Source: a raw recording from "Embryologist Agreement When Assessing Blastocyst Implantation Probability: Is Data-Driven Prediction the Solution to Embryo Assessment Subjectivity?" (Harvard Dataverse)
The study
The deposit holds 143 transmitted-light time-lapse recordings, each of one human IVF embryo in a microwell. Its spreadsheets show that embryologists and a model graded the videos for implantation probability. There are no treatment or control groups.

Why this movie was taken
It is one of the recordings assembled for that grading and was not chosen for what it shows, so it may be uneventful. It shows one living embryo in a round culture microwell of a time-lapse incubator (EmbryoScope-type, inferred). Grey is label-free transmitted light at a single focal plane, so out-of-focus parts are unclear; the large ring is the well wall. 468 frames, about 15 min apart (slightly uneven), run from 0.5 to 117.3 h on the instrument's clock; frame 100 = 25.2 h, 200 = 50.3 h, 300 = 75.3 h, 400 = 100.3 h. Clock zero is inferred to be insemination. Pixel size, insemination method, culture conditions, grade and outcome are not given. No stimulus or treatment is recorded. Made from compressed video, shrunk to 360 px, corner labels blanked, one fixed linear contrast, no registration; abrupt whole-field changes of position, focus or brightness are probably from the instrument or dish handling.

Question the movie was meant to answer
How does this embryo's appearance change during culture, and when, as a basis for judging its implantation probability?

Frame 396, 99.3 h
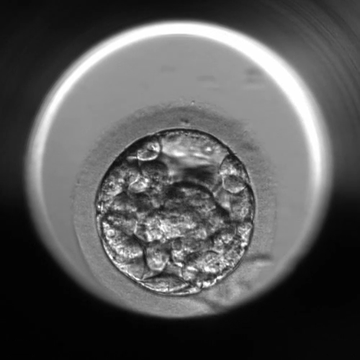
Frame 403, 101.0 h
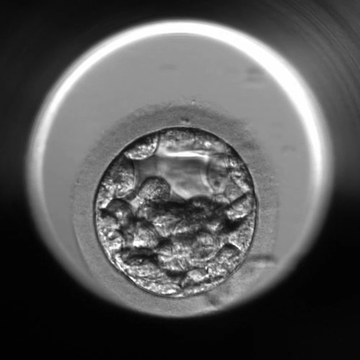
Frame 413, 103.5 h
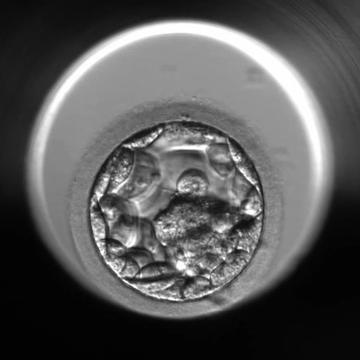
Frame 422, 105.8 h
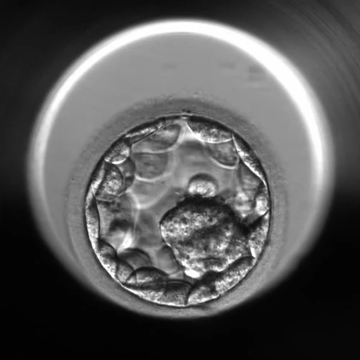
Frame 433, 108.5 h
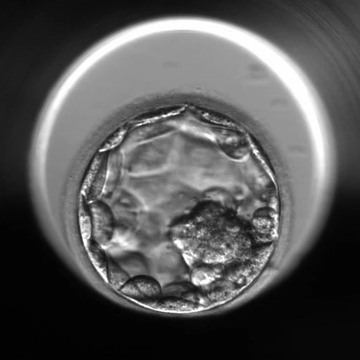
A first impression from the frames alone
The trophectoderm tents at the site of a pre-existing mark in the zona. Seen: a small dark speck sits in the upper zona from 0.5 h and stays close to the same place. At about 105.8 to 108.5 h the expanding wall is pulled into a point at nearly the same angular position, where two wall cells meet; it is smooth again by about 110.3 h. The notes treated the tent as a junction adhering to the zona or a local weak point and did not connect it with the speck. Inference: the speck may be a local zona irregularity (old cumulus-process channel, injection track, trapped debris or sperm) that pins or admits the trophectoderm. Such a site could bias where a blastocyst sticks or hatches. Chance alignment is the main alternative.

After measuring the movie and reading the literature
Embryo wall notch meets a zona mark
In one embryo, a small mark visible in the egg coat from the first hour later sat just above a notch where two cells of the outer layer met; similar notches form in other embryos without a mark, so the match may well be chance.

The tests that would show holding have not been run: other focal planes and full-resolution frames are not available here, and a blind survey across the 143 recordings is beyond the four movies opened. What follows is one speck in one embryo.

A human blastocyst expands inside its zona pellucida until the outer cell layer, the trophectoderm, presses against it. The first reader saw that layer drawn to a point under a speck in the zona, and suggested the speck might hold it.

The speck is real and in the right place. It sits in the inner zona from the first frame, rides outward as the zona stretches, and keeps its angle about the embryo centre within about 3 degrees, so it is not on the dish. Its shading resembles the zygote's, which suggests a dense inclusion rather than an empty hole (inference).

The point has a simpler origin. Until frame 420 one broad cell lies under the speck; 15 minutes later two cells and a cleft lie there, most likely a division, unseen between frames. By eye and kymograph the cleft stays 2-4 degrees left of the speck until frame 434, then vanishes by 435. The automated offset agrees for frames 421-425 but scatters afterwards. Most of the tent is the cavity-side notch: the outer border is flat or slightly inward under the speck, and the large readings at 433-434 are tracking errors.

Other embryos supply the control. DYUM_571 and EQWJ_737, 2 of 3 opened, form similar notches with no mark above. In QJYW_161 cells leave through a visible zona lesion, showing that a gap can locate extrusion, not that a speck can.

Two details keep the idea open: the inner zona line stays kinked at the speck through frame 457, and a second junction comes beneath it at frame 447. But that one drifted away, so only 1 of 2 stayed. Some neighbouring junctions moved by about 10 degrees, yet others were nearly as still. Sister cells spreading evenly would leave their border still anyway, a match by chance is expected perhaps one time in five, and the speck was chosen afterwards.

No projection or averaging was used, but the view is one plane, compressed and shrunk from 500 to 360 px. That could create the last 1-2 px of rise, not the cleft.

The record does not mention this; the paper could not be opened. The nearest result read is in mouse, where hatching is reported to start at the sperm-made zona gap.

Verdict: alignment confirmed in one embryo, the tent mostly an ordinary junction notch, pinning about one in five.

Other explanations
1. Chance alignment. For: upper-wall junctions lie roughly 25-40 deg apart, so one within about 3 deg of a given mark is expected roughly 15-25% of the time (my estimate, no permutation run); mark chosen after the fact. Against: a second junction also came beneath it, though on the same patch of wall and not independent. About 75%; this is the chance form of the ordinary-notch explanation.
2. Mechanical pinning or a process entering a zona pit. For: apex reaching the left dot in frames 432-434, kinked zona line, fine line beneath the speck at frame 442. Against: the steadiness and outer-border results above; similar V without a mark in DYUM_571; second junction left. About 20%.
3. The zona irregularity orients the cleavage plane. For: the cleft opens almost under it. Against: one event, no spindle, no comparison. Under 5%.
4. Optical or processing artefact. The inclusion and bright patch could distort the wall edge, and compression and shrinking could blur it; plausible for the last 1-2 px of outward rise and for the fine line at frame 442, not for the cleft, which continues far below the speck.
5. Speck on the dish or outside the zona: rejected.

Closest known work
PMC5911372 (opened at passages), the nearest: mouse fertilised embryos are reported to prefer to start hatching at the sperm-made zona gap; a drilled breach of about 5 um in parthenogenetic embryos started extrusion but final hatching occurred elsewhere, and a breach of about 1 um had no effect. Same: a small pre-existing zona defect locates a trophectoderm event. Differs: mouse, a breach, real extrusion. Left as new: only one human example of a notch alongside a zona speck, with no extrusion and no shown cause.
PMC7015891 (opened at passages): mouse hatching-site positions relative to the inner cell mass; mentions small trophectoderm projections penetrating the zona in IVF and ICSI embryos. No zona marks followed in the passages read.
PMC12985992 (opened at passages): human time-lapse zona thinning; nothing on local inclusions in the passages returned.
PMC11595650 (abstract only): zona thickness during human blastocyst expansion.
PMC10790733 (abstract only): sperm entering trophectoderm of zona-free monkey blastocysts.
PMC3463667 (opening only): sperm seen within human zona by time-lapse, compatible with one identity for the speck.

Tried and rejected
The first speck tracker ran onto the dark cell wall after frame 420; replaced by template tracking. Whole-circle fits settled on wrong edges late in the movie, so speck-to-wall distances after frame 424 in a check are not used. Edge peaks in frames 433-434 (5-6 px; 3.3 and 6.1 px) follow an inner bright edge and are not evidence of outward tenting. Local circle fits from frame 438 failed. QJYW_161's zona lesion, absent at frame 260 and present at 300, looks made rather than natural (inference: assisted hatching), so it only shows that a zona gap can locate extrusion. No speck-linked event was found in EQWJ_737 or DYUM_571.

